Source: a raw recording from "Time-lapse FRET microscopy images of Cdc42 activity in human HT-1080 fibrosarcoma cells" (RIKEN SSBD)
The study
HT-1080 cells carrying a FRET sensor for Cdc42 (11 recordings) or Rac1 (8 recordings) were replated on collagen-coated glass for about 1 hour, then filmed during spontaneous random migration.

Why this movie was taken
It is one of the Cdc42 recordings, collected to relate local GTPase activity to edge movement; it was not chosen for any event. A live cell expresses membrane-targeted Raichu-Cdc42, in 10% serum, with no stimulus or drug recorded. Widefield, 60x oil. Left, grey: CFP + FRET emission, the amount of sensor, not activity. Right, same field and time: FRET/CFP ratio, reporting Cdc42 activity, blue (1.45) to red (1.76); brightness follows sensor intensity and very dim areas are black. Each panel is 99 µm wide, 0.329 µm per pixel. There are 121 consecutive frames; the interval is uncertain (archive 10 min; about 1 min inferred as more likely), so use frame numbers. Background was subtracted and channels smoothed; bleaching was not corrected, so slow whole-cell colour drift may be technical. Fine speckle is noise; ratios at dim edges or on debris are unreliable.

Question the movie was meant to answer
How, if at all, does local Cdc42 activity relate to protrusion and retraction of the cell edge?

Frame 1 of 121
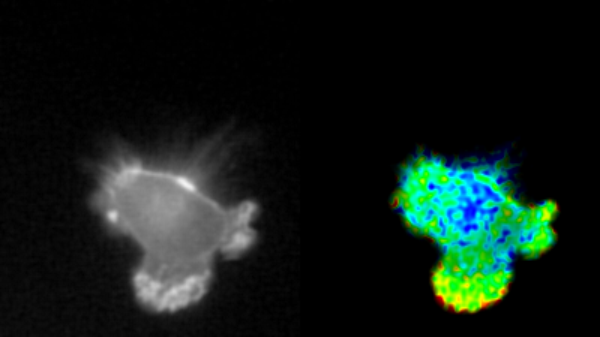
This HT-1080 fibrosarcoma cell crawls by coupling actin-driven protrusion at one edge to adhesion release and contraction elsewhere. Cdc42, a membrane-associated GTPase, is switched on by GEFs and off by GAPs; when GTP-bound it can drive actin assembly through N-WASP and Arp2/3 or formins, and it also helps set polarity through PAK and Par proteins. Raichu-Cdc42 sits in the membrane and reports the local balance of GEF and GAP activity rather than endogenous Cdc42 directly. The recording asks whether that balance changes before, with or after the edge moves.

The cell already appears polarised. It extends a broad lobe at the bottom and a smaller one at the side, both with bright, folded membrane that suggests ruffling. The opposite margin is smooth and trails fine, straight fibres, probably retraction fibres left on the collagen as that edge withdrew, though filopodia are possible from one frame. Sensor activity is highest in the broad lobe, especially toward its rim, intermediate in the small lobe and the far flank, and lowest over the central body and fibre-bearing margin. Extra folded membrane alone should largely cancel in the ratio, but the extreme values at the dim rim are unreliable. Whether the active lobe is advancing remains to be seen.

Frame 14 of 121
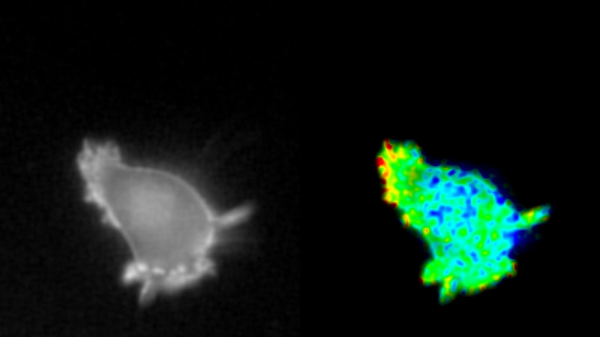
The cell is moving its protrusive site rather than keeping one front. The broad, Cdc42-active lobe advances only about 2 µm by frame 3. Its activity then falls over frames 3–6, while the edge is still within about 2 µm of its furthest reach; most of the shortening follows by frame 10. A brief rise returns at one corner near frame 12. The small side lobe spreads about 5 µm by frame 5 and stays out through about frame 9, although its activity has dropped by frame 6. It then collapses over frames 10–12, leaving a tapered, dim tail by frame 14. That remnant supports the earlier retraction-fibre reading, with adhesions probably holding the membrane while contraction pulls the body away. Both lobes therefore lose signalling before they withdraw.

Meanwhile the opposite upper flank narrows to a small knob by frame 10, then grows into a ruffling lobe that now has the highest activity. Here activity and extension rise together from about frame 10, opposite in direction to the old lobes, which uniform bleaching cannot produce. GEF activity has probably shifted between competing fronts. High activity at frame 1 did not predict sustained advance.

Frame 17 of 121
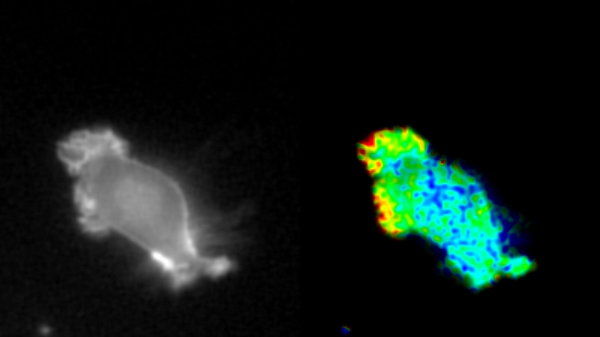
The cell is now consolidating a new front-rear axis. The upper lobe keeps advancing and ruffling, and the neighbouring flank adds a second lobe: a small bulge at frame 15 that spreads through frame 17. Cdc42 activity is high in both. In the second lobe it is only moderately raised when the bulge appears and strongest at frame 17, so here activity builds with or after protrusion rather than clearly before it, though earlier rim flecks are too small to judge.

Opposite this front, the old broad lobe collapses into a narrow rear between frames 15 and 16, probably by actomyosin contraction and adhesion release. The tapered side tail is also withdrawn, leaving faint fibres. A dense membrane fold forms at the rear yet has low activity, which argues that piled-up membrane alone does not raise the ratio. A small protrusion beside the rear, present from frame 15, has only moderate activity and shortens by frame 17, so competition between edges is not entirely over.

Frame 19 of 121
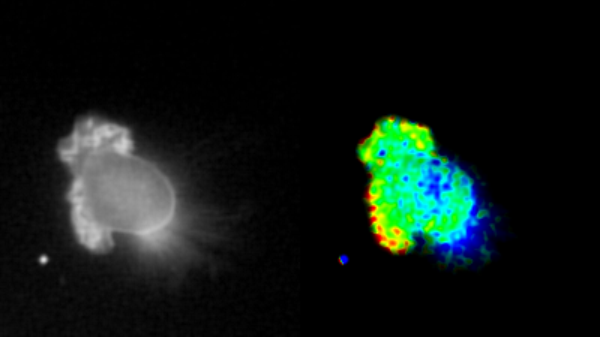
The cell completes its rear release. The narrow rear barely shortens through frame 18, then by frame 19 it is drawn in by roughly 15–20 µm, taking the small competing protrusion and the dense fold with it. The body rounds up and leaves a fan of faint fibres and haze behind. A hold followed by a sudden withdrawal suggests that adhesions resisted actomyosin tension until they failed or detached. Cdc42 activity at the rear was already low and shows no clear burst beforehand; the very low values in the dim haze are unreliable.

The front now has no visible rival. The upper lobe advances a few micrometres although its activity eases slightly. The second lobe lengthens along the flank, with a highly active tip at frame 18, then broadens and extends further at frame 19 with somewhat less activity. Here strong activity accompanies protrusion and may precede its continuation, so the earlier hint that activity follows protrusion is not a general rule.

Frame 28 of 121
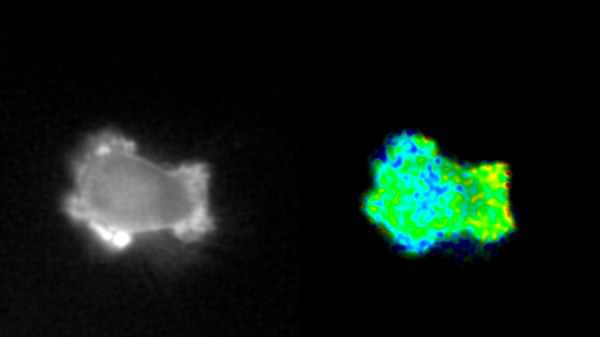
The cell reverses its polarity, building a new front on the margin that had just served as its rear. That margin draws into a point by frame 22, becomes a small ruffling knob at frame 23, then spreads into a broad lobe that advances by about 10–13 µm by frame 28. Its Cdc42 activity is unremarkable at the point, modestly raised in the knob and clearly high from frame 25, so activity again builds with protrusion rather than detectably before it.

Shutdown of the old fronts has a different order. The upper lobe loses activity by frames 21–23 while still extended, then shortens by frame 25. The lower flank lobe stays highly active through frame 23, dims through frame 27, and is mostly drawn in by frame 28, leaving a dense, low-activity fold. Loss of Cdc42 signalling may therefore weaken a front before contraction withdraws it, perhaps as fronts compete for GEFs or other shared components. The axis I called consolidated at frame 17 was only transient.

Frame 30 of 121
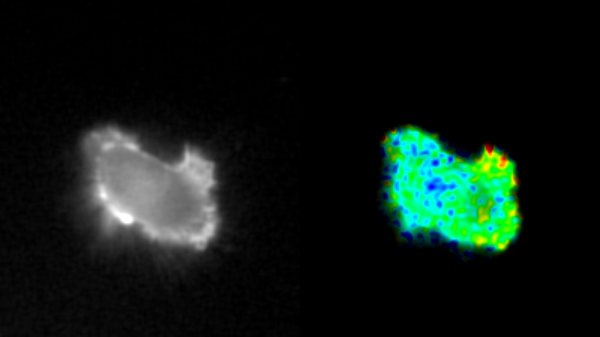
The cell is bringing its rear up behind the new front. The old flank, with its small residual bulge, withdraws by about 6–8 µm, mostly by frame 29, while the front margin gains only a few micrometres. This probably reflects adhesion release and actomyosin contraction. The dense fold flattens against the body with low Cdc42 activity, and faint fibres and haze remain outside it. The former upper lobe persists as a low-activity corner, perhaps still held by adhesions.

The front is splitting its growth between two corners. The upper one extends a narrow spike by frame 30 and keeps the highest activity; the red tip is too dim to trust, but the raised signal behind it is more secure. The lower corner advances about 2–3 µm and broadens along its margin. Activity eases slightly at the corner itself and rises slightly along the newly spreading margin. Cdc42 therefore marks the front as a whole, but local intensity does not simply scale with edge advance.

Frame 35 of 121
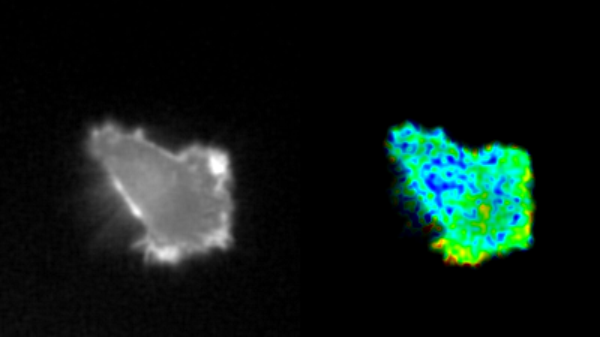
The cell merges its two front corners into one broad front, then shifts its strongest Cdc42 activity along it, so the split at frame 30 was only temporary. The upper spike is gone by frame 31, replaced by a rounded ruffling lobe, and the notch below that lobe fills by frame 32. The front gains about 5 µm overall, with most of the spread over by frame 34.

Activity in the upper corner is high through frame 32, then falls by frames 34–35 while the margin stays extended and a dense ruffle gathers there. Along the lower margin, activity rises over frames 31–32 while the edge moves only about 1 µm; roughly 4 µm of advance follows by frame 35, when this is the most active region and sends short spikes toward the rear. Activity may lead here, although it could also have spread sideways from the neighbouring active corner. GEF activity has probably shifted along the margin; bleaching would not raise one end while the other falls.

The rear flank pulls in about 6 µm and straightens, probably under actomyosin tension between adhesions. The old upper lobe narrows but holds, making small ruffles without net advance.

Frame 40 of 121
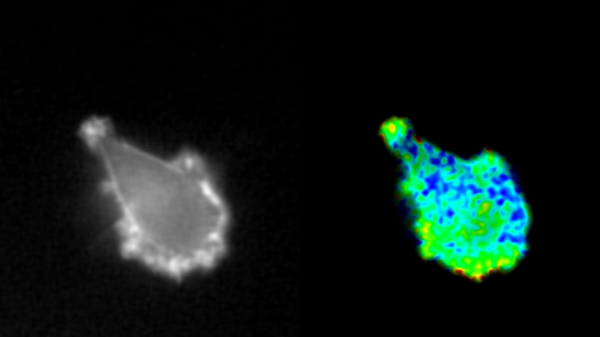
The cell is turning its front downward, while its old upper lobe starts a possible rival at the opposite end. The lower margin, already the most Cdc42-active, advances about 5 µm and spreads around the corner onto the smooth rear flank, where small ruffles appear by frame 40. Its activity peaks around frames 36–37 and eases as the edge keeps spreading, so amplitude again does not track advance.

The upper front corner continues to lose activity by frame 36, then rounds off over frames 37–38, leaving a low-activity fold. That supports signalling loss preceding withdrawal.

The old upper lobe tapers to a point by frames 37–38, then swells into a ruffling knob. Activity rises at the dim tip from frame 38 and is convincingly high in the brighter knob. The earlier fronts also passed through point and knob; perhaps a tethered tip retains adhesions that recruit GEFs. Here activity may slightly precede swelling, but the dim tip leaves this uncertain.

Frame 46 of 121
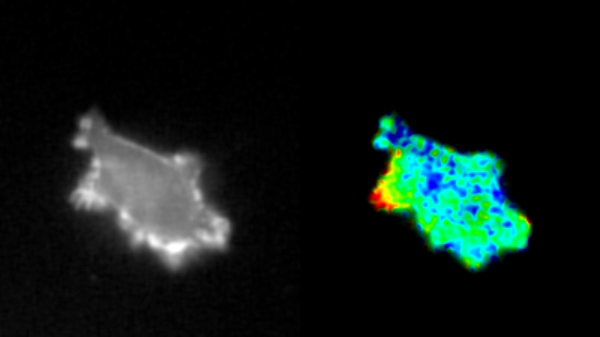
The cell is opening a new front on its formerly smooth flank, between the upper knob and the lower front. A slight bulge there at frame 40 has only modest Cdc42 activity. It becomes a ruffling knob by frame 43 and extends roughly 10 µm by frame 46. Activity climbs alongside and is strongest at the end; by frame 46 the high signal reaches well inside the lobe, beyond the unreliable rim. Here activity again builds with or slightly after protrusion.

The upper knob, my proposed rival, stays active through frame 44 but gains little ground, then dims and breaks into small ruffles. A tethered tip is therefore neither necessary nor sufficient for a lasting front.

The lower front briefly regains activity at frames 41–42, then dims over frames 43–44 with its edge still out. It draws in about 5 µm over frames 45–46, leaving a dense fold, so signalling loss again comes first. Its decline as the flank rises fits competition for GEFs or shared components. Its outer corner nevertheless swells at frame 45 with only moderate activity, so protrusion does not require the strongest signal.

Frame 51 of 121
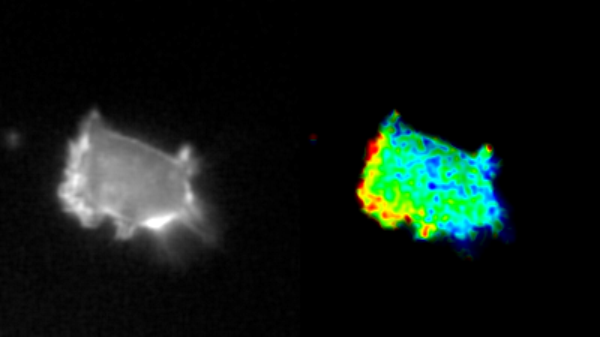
The cell now commits to the flank front and withdraws the margin opposite. The new lobe spreads sideways, filling the notch toward the old upper knob mostly by frame 48, and becomes one broad ruffling front. Its outermost edge gains only about 4 µm. The band of high Cdc42 activity lengthens with it, so signal and edge spread together without a clear lead. The upper knob is no longer a rival, tapering to a low-activity point by frame 49.

The lower margin and its outer corner hold through frame 48, with moderate activity. By frame 49 activity has dropped at both. The corner is still extended and bright with sensor, whereas the lower margin has already begun to pull in. They are drawn in by roughly 7–9 µm through frame 51, leaving fibres and haze, so signalling loss precedes withdrawal at the corner and nearly coincides with it at the margin. Actomyosin contraction and adhesion release probably drive it. The corner's swelling at frame 45 did not last.

Beside the dense fold, a small bulge at frame 50 becomes a distinct knob by frame 51 as activity rises, perhaps as the front extends around that corner.

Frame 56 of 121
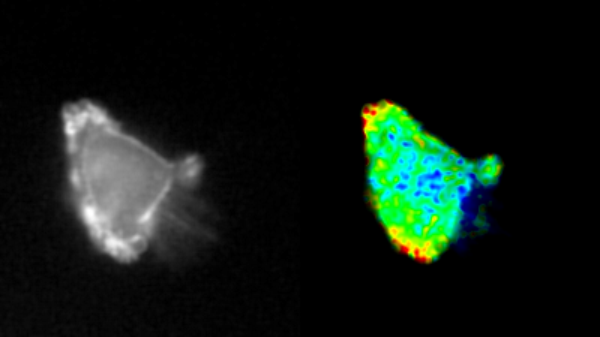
The cell abandons the middle of its flank front and grows from both ends, so the commitment I described at frame 51 was brief. In the middle, Cdc42 activity drops by almost half over frames 52–53 while the edge is still within about 1 µm of its furthest reach; clear withdrawal begins at frame 54 and deepens through frame 56. The corner just below dims at frame 54 while still extended, then is pulled in by frame 55. Signalling loss thus slightly precedes withdrawal in both places.

The old upper tip, which I had dismissed, swells at frames 52–53 beside an already active margin. Its own activity becomes high by frame 54, suggesting active signalling spreads into a bulge already forming. The knob beside the fold merges into a lower lobe that advances about 7–8 µm, its activity rising with it.

The opposite margin withdraws smoothly, probably under actomyosin tension, leaving low-activity fibres. At its upper corner a rounded knob stays behind on a narrowing neck, probably held by adhesions. Its activity rises only to moderate levels, without clear advance. Two opposed fronts now stretch the cell.

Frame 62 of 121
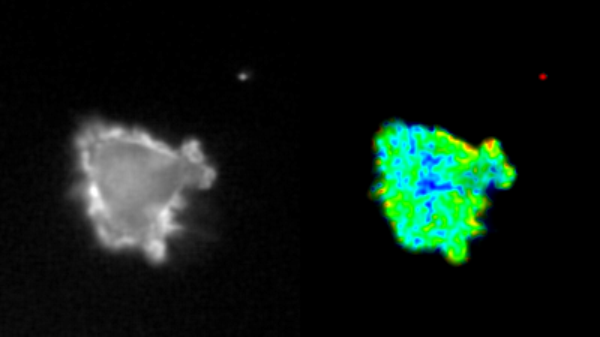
The cell dismantles both opposed fronts and starts reactivating the margin it had been withdrawing, so the two-front stretch at frame 56 was brief. The upper front loses most of its high Cdc42 activity by frame 58 while still extended, then is drawn in by roughly 8 µm, mainly over frames 60–62. This again places signalling loss before withdrawal. The lower front first flattens and broadens, dims steadily from frame 57, and pulls in by 3–4 µm at its old edge by frame 62.

The tethered knob I described as not advancing now becomes a two-lobed, ruffling protrusion, and its neck widens. Its activity is patchy through frame 60, then more securely high in one lobe at frames 61–62, without a clear lead. The adjoining upper margin also gains activity and ruffles. The lower corner sends small protrusions onto the fibre-bearing flank, which already fills by about 4 µm from frame 60 with only moderate activity. The cell as a whole neither dims nor changes its average activity, so these opposite local changes are not bleaching. GEF activity has probably been redistributed, with no dominant front yet.

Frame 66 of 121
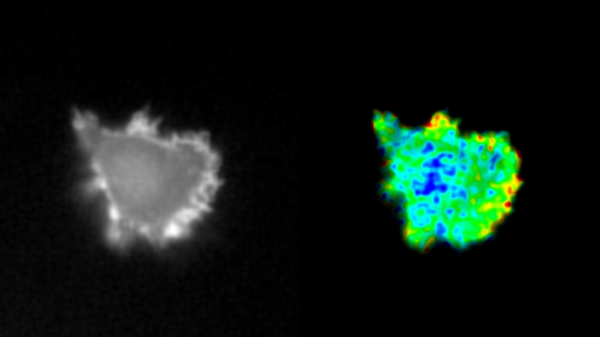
The cell resolves the leaderless state of frame 62 by building one continuous ruffling front on the margin it had been withdrawing. The reactivated tethered knob and the lower corner are joined as the concave, fibre-bearing flank between them fills by another 7 µm or so. This edge was already moving before frame 62 and keeps an almost steady pace of about 2 µm per frame. Cdc42 activity, only moderate at frame 62, climbs to a peak in a band several micrometres deep at frame 64, then narrows toward the rim by frame 66. Activity therefore builds during an advance already under way rather than launching it, and its peak brings no faster growth. Sideways spread from the knob may also help close the notch.

The lower corner's small protrusion loses activity at frame 63 and is drawn in by frame 64, so loss and withdrawal nearly coincide. On the upper margin, a bulge at frame 63 has moderate activity, then becomes a highly active, spiky lobe by frame 66, activity again building with growth. The far upper corner pushes out a tapered tip by about 4 µm over frames 63–65. Its activity rises briefly at frame 64 and then eases while the tip stays out.

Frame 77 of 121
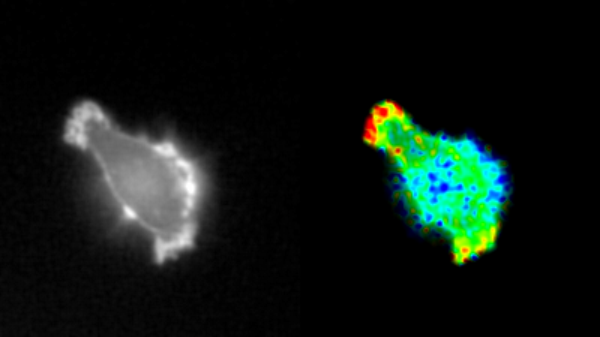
The cell gives up the continuous front and repolarises toward the tapered upper corner, so the resolution I described at frame 66 was temporary. The old front gains only a few micrometres and keeps high rim activity through about frame 70. Cdc42 activity has fallen by frame 73 with the edge still extended; withdrawal is about 3 µm by frame 75 and 7–8 µm by frame 77, leaving dense, low-activity folds. The spiky upper lobe loses activity and flattens by frame 70. It regrows slightly to one side with moderate activity at frames 72–73, dims again by frame 75 while still out, and is pulled in by roughly 10 µm between frames 75 and 77. Both cases place signalling loss before withdrawal, probably by actomyosin contraction.

The tapered corner first shortens and blunts by frame 70. It becomes a small, moderately active knob at frame 71, then a strongly active lobe that advances about 10 µm by frame 77, so activity and protrusion build together. GEF activity has probably moved here as the old front declined. A smaller, moderately to highly active lobe grows at the opposite end from about frame 75, stretching the cell between unequal fronts.

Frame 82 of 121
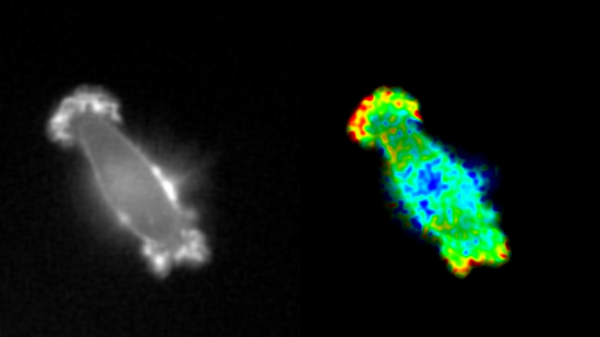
The cell is now elongating between two opposed fronts rather than letting one win. The upper lobe fans out from a knob into a cap almost twice as wide, while its leading edge gains about 5–6 µm. Its Cdc42 activity stays high throughout, but from frame 80 it eases over much of the cap and remains strongest along the outer rim on the side away from the old front. Spreading thus continues without further rise in activity. The lower lobe advances about 4–6 µm and splits into two ruffling lobes by frames 80–81. Its activity is moderate to high, with the rim extremes too dim to trust, so weaker signalling still supports protrusion.

The old front, already low in activity, draws in by roughly 6–7 µm more and compacts into one dense fold, leaving low-activity fibres. Actomyosin contraction probably drives this, though pulling by the two ends could also narrow the flanks. Simultaneous fronts suggest that competition does not always silence the weaker one quickly.

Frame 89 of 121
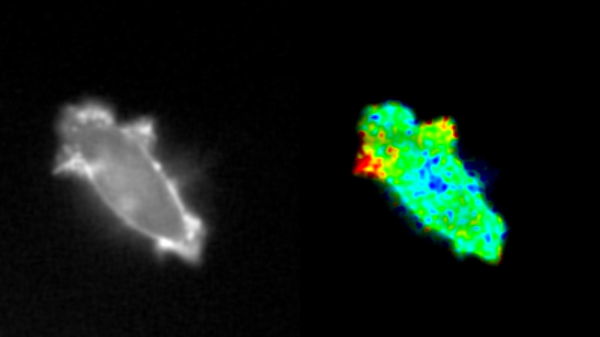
The cell gives up both opposed fronts and starts two new ones on the flanks just behind the upper cap, so the elongation seen at frame 82 was brief. The cap's Cdc42 activity falls over frames 83–85 while its edge stays extended; the edge then withdraws by roughly 5 µm through frame 89. Signalling loss again precedes withdrawal, probably by actomyosin contraction. The lower end also dims, its two lobes collapsing into one tapered corner by frames 84–85, which then largely holds, perhaps on adhesions.

On the side of the old front, a small bulge and a local rise in activity appear together at frame 86, and both grow through frame 89. On the opposite flank, activity is raised just behind the cap from frame 86 along a nearly smooth margin, before a pointed, highly active lobe emerges at frames 88–89. Activity may therefore lead here by one or two frames. That signal is continuous with what remained at the cap's side, so an existing active patch has probably slid down the margin as the tip shut down, rather than arising anew.

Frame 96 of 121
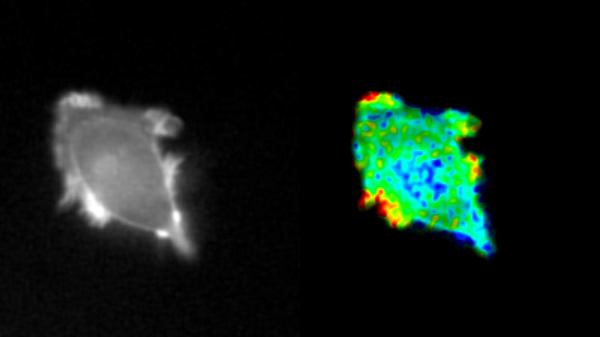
The cell turns the pointed flank lobe into a broad front, then breaks that front into separate active sites. The lobe widens by frame 91 and becomes a continuous rounded margin by frame 93, with high Cdc42 activity spreading along it toward both the cap and the rear. The active band then thins. In its middle, activity drops sharply from frame 93 and is low by frame 96, while the edge slips back by about 3–4 µm, so here loss and a modest withdrawal run nearly together.

Activity persists lower on the flank, where it already lines the margin at frame 93; a dense ruffling knob follows over frames 94–96, a possible short lead. In total this flank advances about 8–10 µm. The knob is both dense and highly active, unlike the low-activity folds left by withdrawn fronts. The opposite shoulder keeps extending outward after its activity eases around frame 94, and its notch with the cap fills at low activity, so expansion does not require a sustained signal. The cap's corner reactivates at frames 95–96.

The rear tapers into a low-activity tail whose tip retracts only a few micrometres, probably held by adhesions. On the fibre-bearing flank, tiny spikes at frame 95 precede clear activity at frame 96.

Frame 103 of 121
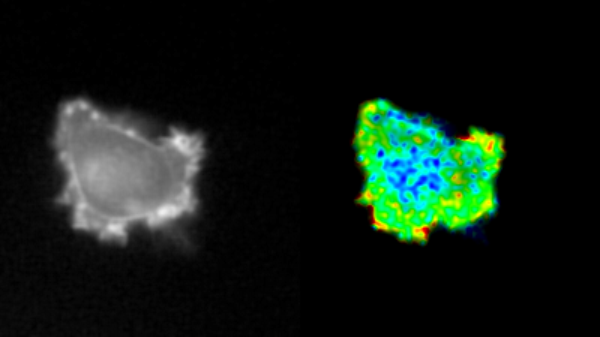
The cell lets go of its tapered rear and builds a broad front on the fibre-bearing flank beside it. The tail's main mass pulls in by roughly 10 µm, mostly between frames 96 and 97, leaving low-activity fibres, probably as adhesions fail under actomyosin tension. The small active spikes on that flank become a lobe by frame 98. Moderate-to-high Cdc42 activity fills the lobe by frame 99 and concentrates at its upper corner by frame 101, where activity and protrusion grow together. The middle of the lobe keeps advancing as its activity eases. The edge gains about 6–7 µm in all.

The adjoining upper shoulder, which had expanded at fading activity, turns low at frame 98 while still extended, and is drawn in by frame 101: signalling loss before withdrawal. The middle of the opposite flank, which had slipped back as it dimmed, now holds its position at low-to-moderate activity, so low signalling does not always lead to continued retraction. The dense knob below it spreads several micrometres around the old rear as ruffling lobes. Its activity stays high through frame 100 and then eases.

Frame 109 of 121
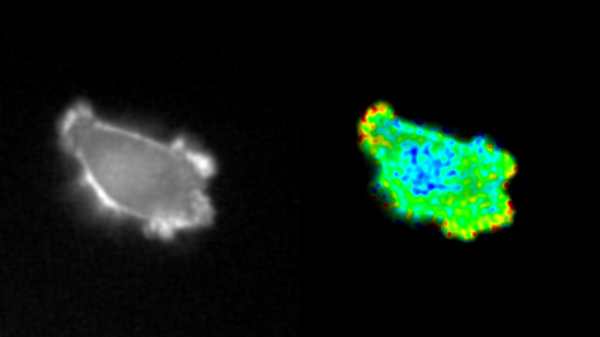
The cell abandons the ruffling lobes beside its old rear and elongates between the upper cap and a front near the former tail. The lobes' Cdc42 activity drops from patchily high to moderate or low by frame 107 while their edge stays mostly extended. They then collapse by roughly 5–9 µm over frames 108–109 into a dense, smooth fold, again placing signalling loss before probable actomyosin withdrawal. Unlike earlier folds, this one is not lower in activity than the rest of the cell. A thin process on the same flank lengthens through frame 107 with high but dim signal, then dims and shortens together at frame 108, so activity at a tip does not protect it.

The fibre-bearing front moves its active site. Its upper corner dims over frames 105–106 and partly pulls in, while its side still bulges outward by about 5 µm at moderate activity. The lower corner spreads about 4–5 µm across the old rear as activity rises, clearest at frame 108. The cap reactivates from frame 107 without net advance; its knob shape comes mainly from the withdrawing flank.

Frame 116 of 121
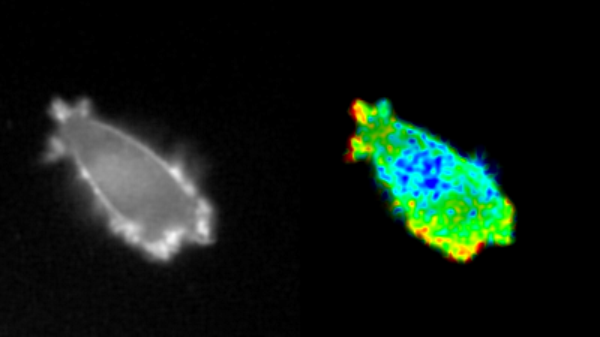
The cell strengthens its elongated axis by narrowing the fibre-bearing flank and pushing its lower front onto the flank it had just withdrawn. Cdc42 activity shifts along this front: the corner beside the fibre-bearing flank is highly active at frame 111, then eases by frames 113–114 without collapsing. The opposite corner is at least as active from frame 111 and the stronger site by frames 113–114. The front gains about 7–8 µm overall, and the active band spreads with its ruffles past the old dense fold, with no clear lead over most of it.

The upper part of the fibre-bearing flank loses its moderate activity and withdraws in parallel, by about 8 µm from frame 110 through frame 116, leaving low-activity fibres. Just below it, activity has fallen by frames 113–114 with the edge only 1–2 µm back, and a further 2–3 µm of withdrawal follows. Signalling loss and probable actomyosin contraction thus coincide in one place and follow in sequence beside it.

The cap splits into small knobs and extends a few micrometres sideways. Its two outer knobs are highly active, though their rims are dim, while the neighbouring inner knob is low. GEF–GAP balance can thus probably differ over a few micrometres, and ruffling does not require high activity.

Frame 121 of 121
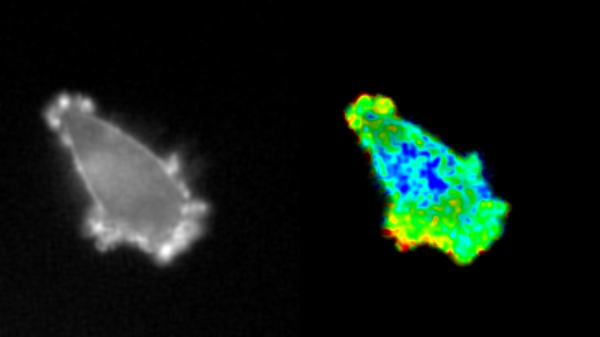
The cell ends the recording still unsettled, breaking its lower front into two lobes while keeping the opposed cap. On the smoother flank, part of the margin already active at frame 116 forms a small bulge at frame 117, then a ruffling lobe that advances about 6–7 µm. Its Cdc42 activity becomes securely high by frame 119, so activity and protrusion grow together, perhaps from an active patch that was there first. The neighbouring tip eases from high to moderate activity by frame 120 and slips back only slightly, so a partial loss need not trigger prompt withdrawal.

The cap's side knob is drawn in by about frame 120. Its ratio looks high only at the dim rim and is unremarkable in the brighter part, so it is not a secure case of an active edge retracting. The inner knob swells at frames 120–121 and gains activity only by the end. On the fibre-bearing flank, a small protrusion extends with low-to-moderate activity.

Across the movie, Cdc42 activity marks most expanding fronts, usually building with or shortly after edge advance, and often falls before retraction, but neither relation is strict. Adhesion, contraction and other GTPases probably decide the rest; this sensor cannot establish causality.

